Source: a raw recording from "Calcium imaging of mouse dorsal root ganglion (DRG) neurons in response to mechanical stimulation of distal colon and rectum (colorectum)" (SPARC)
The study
The authors keep mouse dorsal root ganglia (DRG) connected to the colorectum ex vivo in warm Krebs solution, apply mechanical and chemical stimuli to the colorectum, and image the ganglia to find which neurons respond and where they lie.

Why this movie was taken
It is one of many recordings across ganglia and stimuli. This is a T12 ganglion of a 16-week female mouse, zymosan group; the file name indicates mucosal shear (fluid flow along the colorectal lining; 20-30 ml/min in the record). VGLUT2 sensory neurons express GCaMP6f (brighter when calcium rises); widefield. Only a small share of a ganglion's neurons serve the colon. Top: fluorescence as deposited, reduced in size. Bottom: same field, aligned, showing each spot's rise over baseline relative to its surroundings (black none, white 4%), lightly smoothed; it hides field-wide changes, and focus shifts, movement or debris can light it up. Rings or crescents when tissue shifts are probably dust. 175 frames, 0-34.8 s, one in 12 of 2100, so brief events can be missed. Stimulus onset and scale are not recorded; the record's frame rate does not fit this file.

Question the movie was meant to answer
Do any neurons in this ganglion change their calcium signal during colorectal mucosal shear, and if so which and when?

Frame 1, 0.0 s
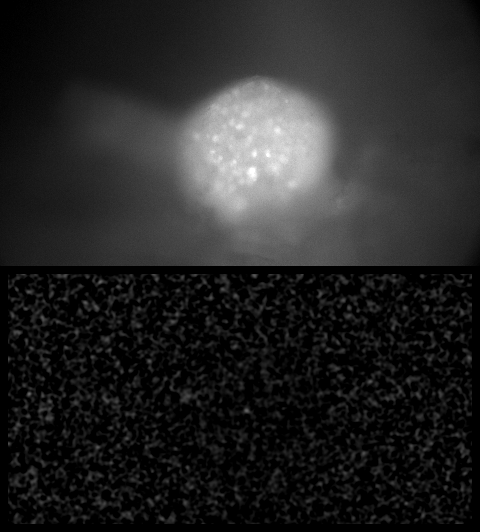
This is a T12 dorsal root ganglion, a compact cluster of sensory cell bodies still wired to the colorectum. Each neuron is pseudounipolar: one branch of its axon runs to a peripheral target and the other to the spinal cord. Thoracolumbar colon afferents travel mainly in the splanchnic nerves, and in tracing work only scattered T12 neurons reach the mouse distal colon (PMC11263295), so most cells here serve skin, muscle and other viscera. Fluid shear along the mucosa should deform endings in or near the lining and open mechanosensitive channels. If spikes result and invade the soma, voltage-gated channels admit calcium and GCaMP6f brightens within a fraction of a second, then fades over roughly a second after firing stops. Zymosan is known from other work to sensitise colorectal afferents, so it may have lowered thresholds here.

At this moment most of the ganglion appears to be at rest. Scattered somata stand out against a diffuse glow from deeper, out-of-focus cells, and a dim nerve or root leaves one side. The brightest somata need not be active: reporter level, resting calcium and depth all set brightness. The rise-over-baseline map is mostly fine speckle, as strong outside the ganglion as within it, but a cell-sized patch at the left edge already stands slightly above it, at a little under 1%. That neuron may have been firing before the recording began; one frame cannot tell.

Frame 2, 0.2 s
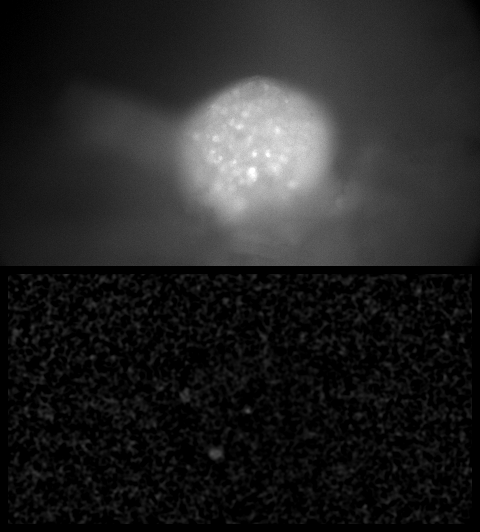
One neuron near the lower left margin of the ganglion has probably just let calcium into its soma. A compact, cell-sized patch, absent at the start, now stands clear of the speckle with a rise of roughly 1 to 1.5%. It overlies dim, slightly blurred somata, so the cell may lie below the focal plane. Out-of-focus light from its neighbours would then dilute its true calcium change. A rise within 0.2 s fits a few spikes invading the soma and opening voltage-gated calcium channels, and the restriction to one spot argues against a shift of the whole tissue.

With only one frame so far, local movement or debris is not excluded. Even a real transient could be spontaneous firing or input from another organ, because stimulus onset is unknown. Two fainter spots, one at the left edge and one near the centre, were already present in the first frame and have not clearly grown. The other neurons show no detectable rise.

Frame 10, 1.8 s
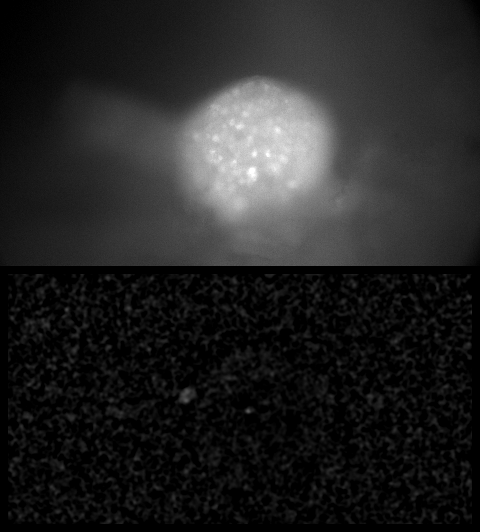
The lower-left neuron has completed a brief calcium transient, while a second neuron at the left margin has started one. In the first cell the GCaMP6f signal was strongest near 0.4 s, weakened from 0.8 to 1.2 s, was faint at 1.6 s and nearly gone by 1.8 s. A quick rise and slower fade fit a short burst of spikes, after which pumps and buffers clear calcium and the reporter releases it. That course makes debris less likely.

The left-edge cell's early signal, already present in the first frame, faded by about 0.8 s, then returned at 1.6 s and grew to about 1.5% at 1.8 s. The earlier glow was therefore probably the tail of a previous transient, suggesting intermittent firing. The two cells are out of step, which argues against whole-tissue movement and for separate inputs or spontaneous activity; neither can yet be tied to shear. The tiny central spot stays nearly steady and is smaller than the active somata, unlike a spike-driven transient.

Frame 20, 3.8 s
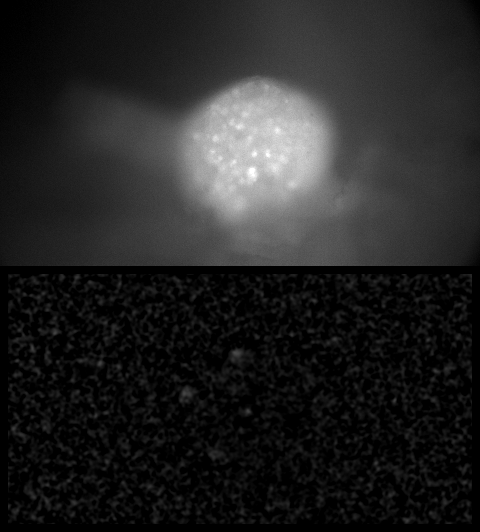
Three neurons now appear to be firing intermittently, and their rises begin close together before they diverge. The left-edge cell, already rising at 1.6 s, loses only about half its signal by 3.2 s, then climbs again to about 0.8% near 3.6 s, probably from new spikes. The lower-left neuron brightens again from 2.2 s, is strongest near 2.4 s at about 0.7%, and fades only partly. That slow decline outlasts its first transient, so further spikes may have kept calcium entering while pumps removed it.

A third neuron, near the upper margin, joins in. It first rises at 2.0-2.2 s, dips at about 2.6 s, then climbs from 3.0 s to nearly 1% by 3.4 s and is broader at 3.8 s, possibly because out-of-focus cells contribute.

The three onsets, at 1.6, 2.0 and 2.2 s, are staggered but fall within about 0.6 s, so a shared input is possible. The later peaks do not coincide, however, and repeated rises of about 1% suit ongoing or spontaneous firing as well as a response to shear. Most somata show no detectable change.

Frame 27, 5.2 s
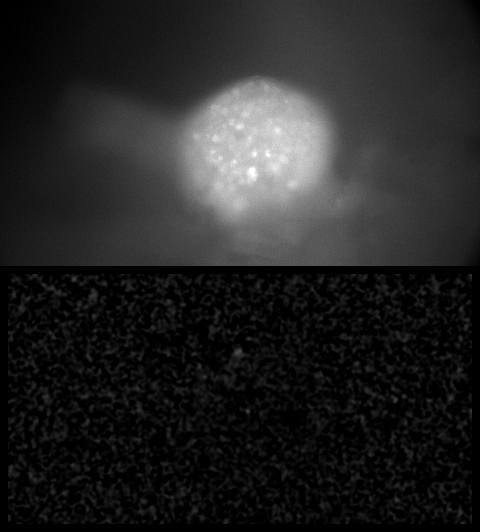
The upper-margin neuron reaches its highest calcium while the other two active cells return to baseline. Its GCaMP6f signal contracts to a compact spot and peaks from about 4.2 to 4.8 s, at roughly 1 to 1.5% over baseline, before dimming at 5.0-5.2 s. A climb spread over more than a second since 3.0 s suggests repeated spikes rather than one brief burst. The broader glow at 3.8 s has faded separately, which fits a contribution from a neighbouring or deeper cell.

The left-edge cell's rise near 3.6 s fades from 4.0 s and is close to baseline by 5.0 s. The lower-left neuron brightens once more at 4.0-4.4 s, to about 0.7%, as strong as its previous rise. That probably reflects another few spikes, and the signal sinks into the speckle by about 5 s. Signals this weak vanish before calcium is fully cleared, so their loss does not time the decay.

No new neuron is recruited, and nothing here marks a shear onset.

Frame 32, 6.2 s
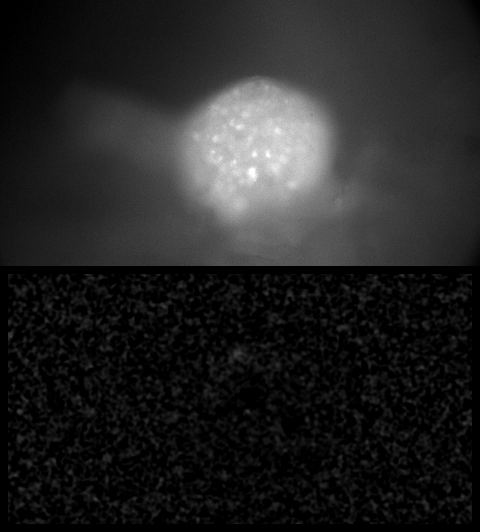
The upper-margin neuron is now the only one clearly holding its calcium up, so firing in this ganglion has narrowed from three cells to one. Its GCaMP6f signal, which was weakening at 5.2 s, recovers slightly at 5.4-5.6 s, then becomes dimmer and more diffuse through 6.2 s. The recovery is small, but a signal visible for about 3 s would be long for one brief burst unless this soma clears calcium slowly. More spikes probably kept topping up its calcium before the input slackened.

The late spreading repeats what happened at 3.8 s. A deeper neighbour may contribute, but a slight focus change could also blur a single cell, so it is not evidence of recruitment.

The left-edge and lower-left neurons stay within the speckle, and no new soma joins. A slowly adapting response to steady shear would fit the upper cell's persistence, but so would ongoing firing.

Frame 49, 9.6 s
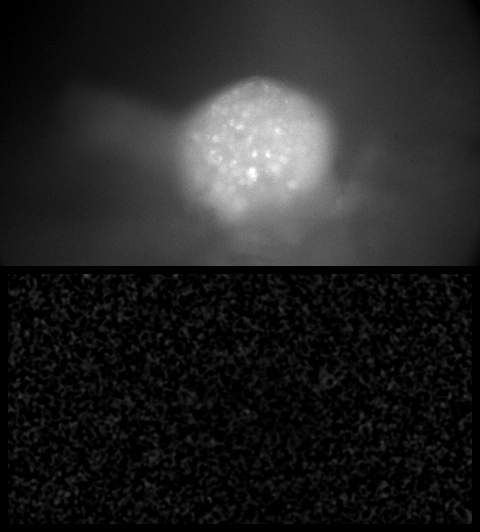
The ganglion falls close to rest as the upper-margin neuron stops firing enough to hold its calcium up. Its GCaMP6f signal dims through 6.4 s and lingers as a faint spot to about 7.2 s, so its raised calcium lasted roughly 4 s from about 3 s. If shear was steady throughout, this cell either adapted or was firing independently of it.

The left-edge neuron shows three small, separate rises: about 0.5% near 6.8 s, 0.6-0.9% at 8.0 s and 0.5% at 9.0 s, each gone within about half a second. Reappearance at one soma, roughly once a second, suggests isolated spikes or very short bursts, each adding little calcium. The ganglion shifts slightly at about 6 s and again from 7.8 s, so rises this weak remain tentative. Such intermittency suits ongoing firing better than a sustained shear response.

A faint, irregular patch at the right margin appears from about 8.2 s, together with the second shift. It lies on the ganglion's edge, so movement explains it better than a recruited neuron. The lower-left neuron stays quiet.

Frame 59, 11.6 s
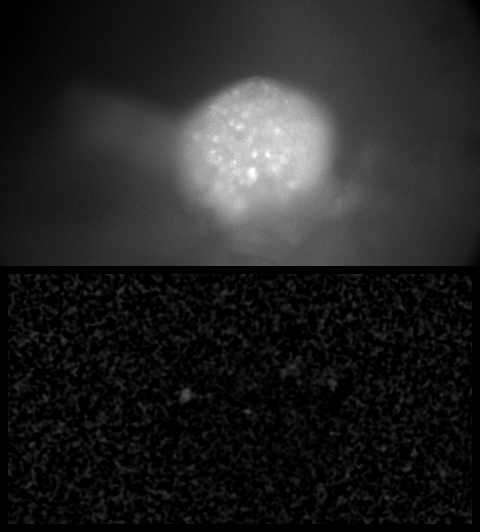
The left-edge neuron is firing again, and this time its calcium builds instead of flickering. Its soma is indistinguishable from the speckle through 10.2 s, shows a faint compact rise at 10.6 s, and strengthens through 11.2 s to roughly 1-1.5% at 11.6 s. A single spike or short burst should peak quickly and then fade. A climb over about a second suggests repeated spikes, each admitting calcium before pumps have cleared the last. Its return at the same site strengthens the case that this is one intermittently active neuron, but its earlier bouts mean this one need not mark shear onset.

The faint patch at the right margin recurs through much of this interval, and a diffuse glow appears nearer the upper right by 11.6 s. These could be weak signals from deep, blurred neurons, but slight movement of the ganglion's edge could also explain the marginal patch, so neither counts as recruitment yet. The lower-left and upper-margin neurons remain quiet.

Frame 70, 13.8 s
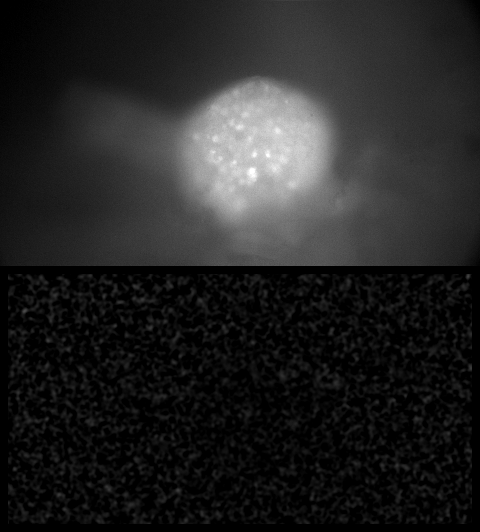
The left-edge neuron has finished its longest bout so far, and the ganglion is again nearly silent. Its GCaMP6f signal holds at about 1-1.5% from 11.6 s, is strongest near 12.4 s, weakens through 13.0 s, and is barely detectable by 13.4 s and gone by 13.8 s. Counting the rise from 10.6 s, calcium stayed up for about 2.5 s. A slow build, a short plateau and a fade of about a second suggest that repeated spikes balanced calcium removal for a while, then stopped or became sparse, leaving pumps and buffers to clear the soma.

The bout began and ended without a partner: the lower-left and upper-margin neurons stay in the speckle. Such isolated firing gives no sign of a common shear onset, though a single colonic afferent with its own threshold remains possible. The diffuse upper-right glow fades without becoming a compact soma, and the right-margin patch only flickers, so neither supports recruitment.

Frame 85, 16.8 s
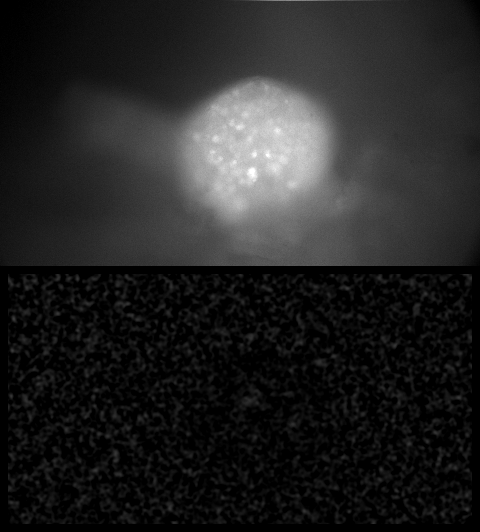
The ganglion stays near rest for these 3 s, its longest quiet spell so far. The left-edge, lower-left and upper-margin somata all remain within the speckle, so none is firing enough to lift its calcium detectably; isolated spikes could still be missed. After its 2.5 s bout, the left-edge neuron does not restart, which fits intermittent firing separated by pauses. If shear is flowing now, it is not driving sustained activity in these three cells; if it has not begun, this is simply baseline.

The only candidate change is a faint, diffuse patch near the middle of the ganglion, hinted at from about 15.2 s, indistinct at 16.4 s and slightly clearer at 16.8 s, still well under 1%. A deep, blurred neuron beginning to fire could produce it, but so could a slight focus change among the bright central somata, so it does not yet count as recruitment.

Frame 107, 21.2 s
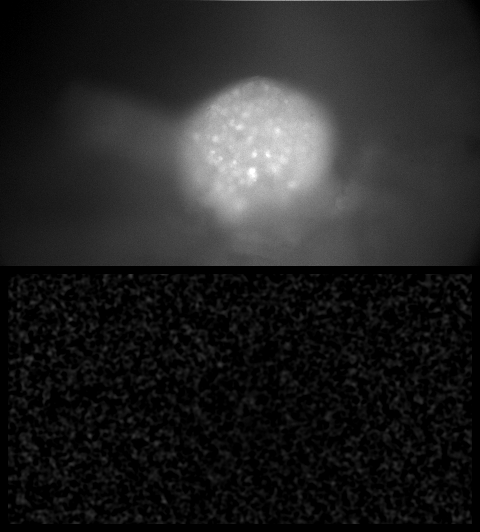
One brief event interrupts the quiet: a candidate neuron toward the ganglion's upper right shows a compact calcium rise at 19.2-20.0 s. Its GCaMP6f signal peaks at about 0.6-0.8% near 19.6 s and is gone by about 20.2 s. A rise and fall within a second, cell-sized and without a matching dim flank, fits a few spikes in a blurred, probably deep soma. It happens only once and overlies no sharp cell, so it stays tentative. The left-edge, lower-left and upper-margin cells remain within the speckle, so none is firing often enough for calcium to accumulate detectably. The left-edge cell's earlier pauses were shorter, so its input or excitability has probably fallen for now.

The faint central patch holds near 0.5% to about 18.2 s, dips at 19.0 s, returns at 19.2-20.6 s and is weaker at 21.2 s. It lies on one flank of a bright central soma, while the tiny spot on the opposite flank has been fading. That pairing points to a slow shift or focus change more than to firing, although a deep cell cannot be excluded.

If shear is flowing, the three quiet cells have adapted, are insensitive to it or do not serve the colon; if it has not started, this is baseline. Silence alone cannot separate these possibilities.

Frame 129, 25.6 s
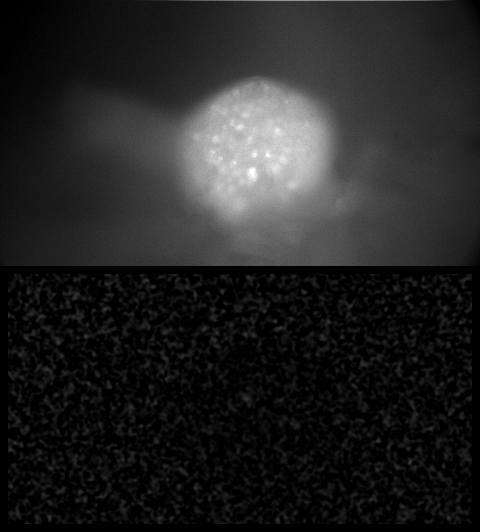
The ganglion stays silent for another 4 s: no soma shows a clear calcium rise after the brief upper-right candidate near 19.6 s. The left-edge, lower-left and upper-margin neurons remain within the speckle. The faint central patch lingers to about 23 s, drops near 24 s and is slightly clearer again at 25.6 s, no stronger than before. An interior soma right of centre may be just beginning to lift from about 25 s, but its rise of under half a percent is not yet separable from noise. The somata keep their resting GCaMP6f glow and stay in similar focus, so a gross loss of focus does not explain the silence.

The timing now matters more than any single transient: the three clearest cells were active only within the first 13 s or so. That clustering slightly weakens my earlier preference for ongoing firing, because it would also fit shear flowing early and then stopping, or afferents adapting to it. Yet their peaks did not line up, and spontaneous bursts from so few neurons could cluster by chance. A later shear onset, if there was one, has recruited no clearly detectable neuron so far.

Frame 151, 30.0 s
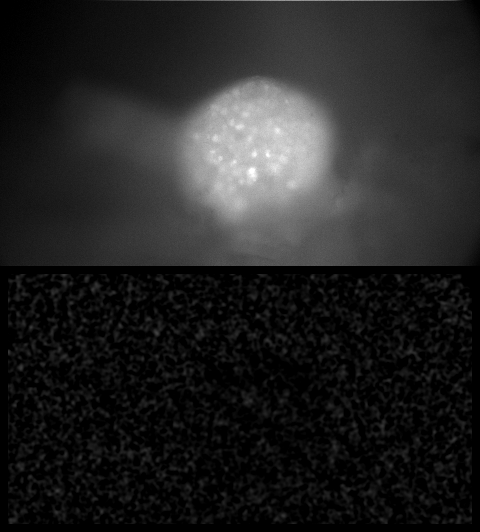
A fourth neuron, in the ganglion's interior just right of centre, has probably fired a bout of spikes, ending the long silence. Its GCaMP6f signal creeps up from about 25 s, climbs steeply from 26.0 s to a plateau near 27.2-28.0 s at roughly 2 to 2.5%, then fades through 29.2 s and is only faint at 30.0 s. A climb of over a second suggests that spikes kept adding calcium faster than pumps removed it, followed by clearance once firing stopped or thinned. The signal is compact and lies just beside a bright in-focus soma, so it probably comes from a small neighbouring cell body near the focal plane, blurred less than the marginal cells. It brightens without a matching dim flank, and the tissue does not shift until about 29.6 s, so movement is an unlikely cause.

The three earlier neurons stay within the speckle. This late bout weakens the case for activity confined to the first 13 s. It could be a delayed shear response, but one cell firing alone equally fits spontaneous activity or non-colonic input.

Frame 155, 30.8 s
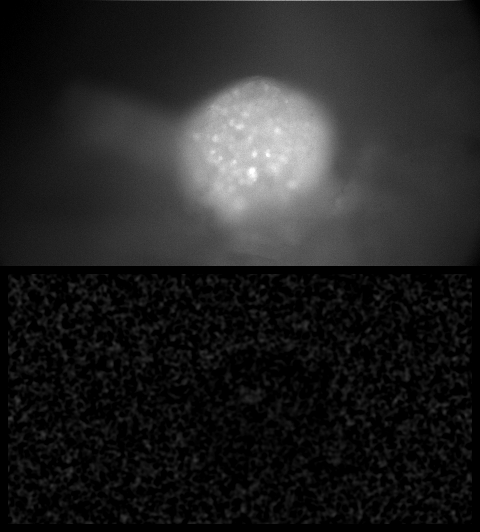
The ganglion has returned to near silence. The interior neuron that fired around 27.8 s keeps only a faint residue and shows no renewed calcium rise, so its bout has not led to sustained firing. The left-edge, lower-left and upper-margin neurons stay within the speckle.

The only other hint of activity is a faint glow near the middle of the ganglion, slightly clearer from 30.2 s and still present at 30.8 s, but well under 1%. It lies where the weak central patch flickered earlier. Recurrence there could mean a deep neuron firing sparsely, with overlying tissue blurring its GCaMP6f signal. However, it has no sharp onset and no soma outline, and the ganglion made a small shift just before, near 29.8 s. Movement or focus among the bright central somata therefore explains it equally well, and I do not count it as recruitment.

Silence here does not exclude shear. In other work colorectal mucosal afferents are usually quiet at rest and answer stroking with only a brief burst (PMC6288476), so steady flow need not hold calcium up in any cell.

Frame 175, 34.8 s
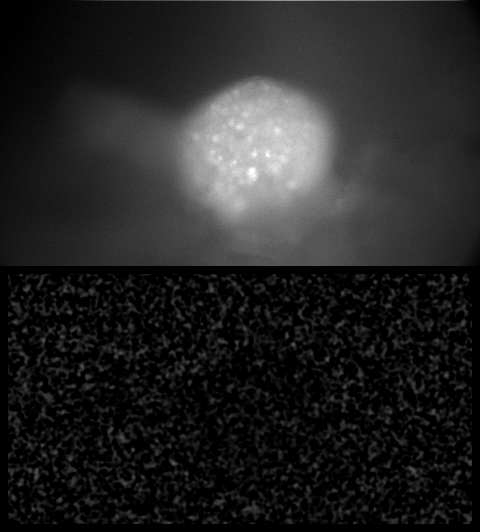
The interior neuron fires again before the ganglion ends the recording near rest. Its GCaMP6f signal, faint since 30 s, rises from 31.2 s to about 1% at 31.6 s and fades by about 33 s. The compact spot lies exactly where this cell was active near 27.8 s, and the tissue stays still during the rise, so a second, shorter burst is likely. This makes it another neuron that fires in separate bouts.

The central glow beside it strengthens to about 0.6-1% at 31.4 s, weakens unevenly and is lost by about 33.4 s. That rise makes sparse firing in a deep neuron somewhat more plausible than I allowed at 30.8 s. With no soma outline, and with earlier flicker that looked like slight movement, the cell stays a candidate. The left-edge, lower-left and upper-margin neurons show no renewed rise. The stronger speckle at 34.8 s extends beyond the ganglion, so it is noise rather than recruitment.

Over the whole movie, four neurons probably changed their calcium: three intermittently in the first 13 s and one near 27.8 and 31.6 s, with weaker candidates at 19.6 and 31.4 s. Their small, mostly unsynchronised rises fit spontaneous or non-colonic firing at least as well as shear responses, and without a stimulus time none can be assigned to shear.

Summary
Sensory neurons in this T12 ganglion relay signals from the colon and other targets. Spikes that reach a soma open voltage-gated calcium channels, GCaMP6f brightens, and clearance then dims it. Most somata kept a steady resting glow throughout, while four probably fired weakly. The lower-left neuron had a brief transient from 0.2 s and two smaller rises near 2.4 and 4.2 s. The upper-margin neuron rose at 2.0-2.2 s, then held its calcium up from about 3 to 7 s, strongest at 4.2-4.8 s. The left-edge neuron fired intermittently: at the very start, near 1.8 and 3.6 s, weakly near 6.8, 8 and 9 s, and in its longest bout from 10.4 to about 13.4 s. A long near-silence followed, broken by one brief upper-right candidate at 19.6 s and a doubtful central flicker. An interior neuron then rose from about 25 s, peaked near 27.8 s, faded by about 30 s and fired again, more weakly, near 31.6 s. A deep central candidate brightened at 31.4 s. The ganglion ended near rest.

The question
The movie answers this partly. Four neurons probably changed their calcium: lower-left (0.2-0.6, 2.4 and 4.2 s), left-edge (0, 1.8, 3.6, 8.0 and 10.4-13.4 s), upper-margin (about 3-7 s) and interior (26-30 and 31.6 s). The left-edge soma at 11.6 s and the upper-margin soma at 5.2 s show this in the frames above; 25.6 and 34.8 s show no clear response. Rises were only about 0.5-2.7%, below the 3% within 200 ms that a similar lumbosacral study used to accept a transient (PMC6513768), so each remains probable, and sparse firing elsewhere could be missed. Whether shear caused any of them is not answered. Stimulus onset is unrecorded. Three cells began rising within 0.6 s of each other near 2 s, but their later peaks did not line up, and spontaneous or non-colonic firing fits at least as well. The durations also depend on an uncertain frame rate.

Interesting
1. The left-edge and interior neurons fired in separate bouts, the longest building over about a second. Mucosal afferents are usually silent at rest and fire briefly when stroked (PMC6288476), so repeated bouts could mean intermittent shear, zymosan-sensitised endings or an excitable soma. I am fairly confident of the recurrence but not of its cause. Long no-flow recordings in zymosan and control mice, then cutting or blocking the peripheral nerve, would test it.

2. The lower-left neuron is the best candidate for a colorectal afferent. In a recording of the same ganglion and focal plane labelled as probable distension, the same soma rose for about 4-5 s late on, while the other three did not. The 5 s length of a distension step (PMC6513768) fits, but the stimulus time is unrecorded there too; my confidence is moderate that it is the same cell and low that distension drove it. Repeated distension and shear with a time stamp would test it.

3. Active neurons rose without clear recruitment of immediate neighbours. Colonic inflammation induced by another irritant increases gap-junction coupling among satellite glia in mouse ganglia (PMC4602093), which could make adjacent neurons activate together. Coupling may be weak here, or too faint to see; my confidence is low. Stimulating single neurons, with and without gap-junction blockers, would test it.

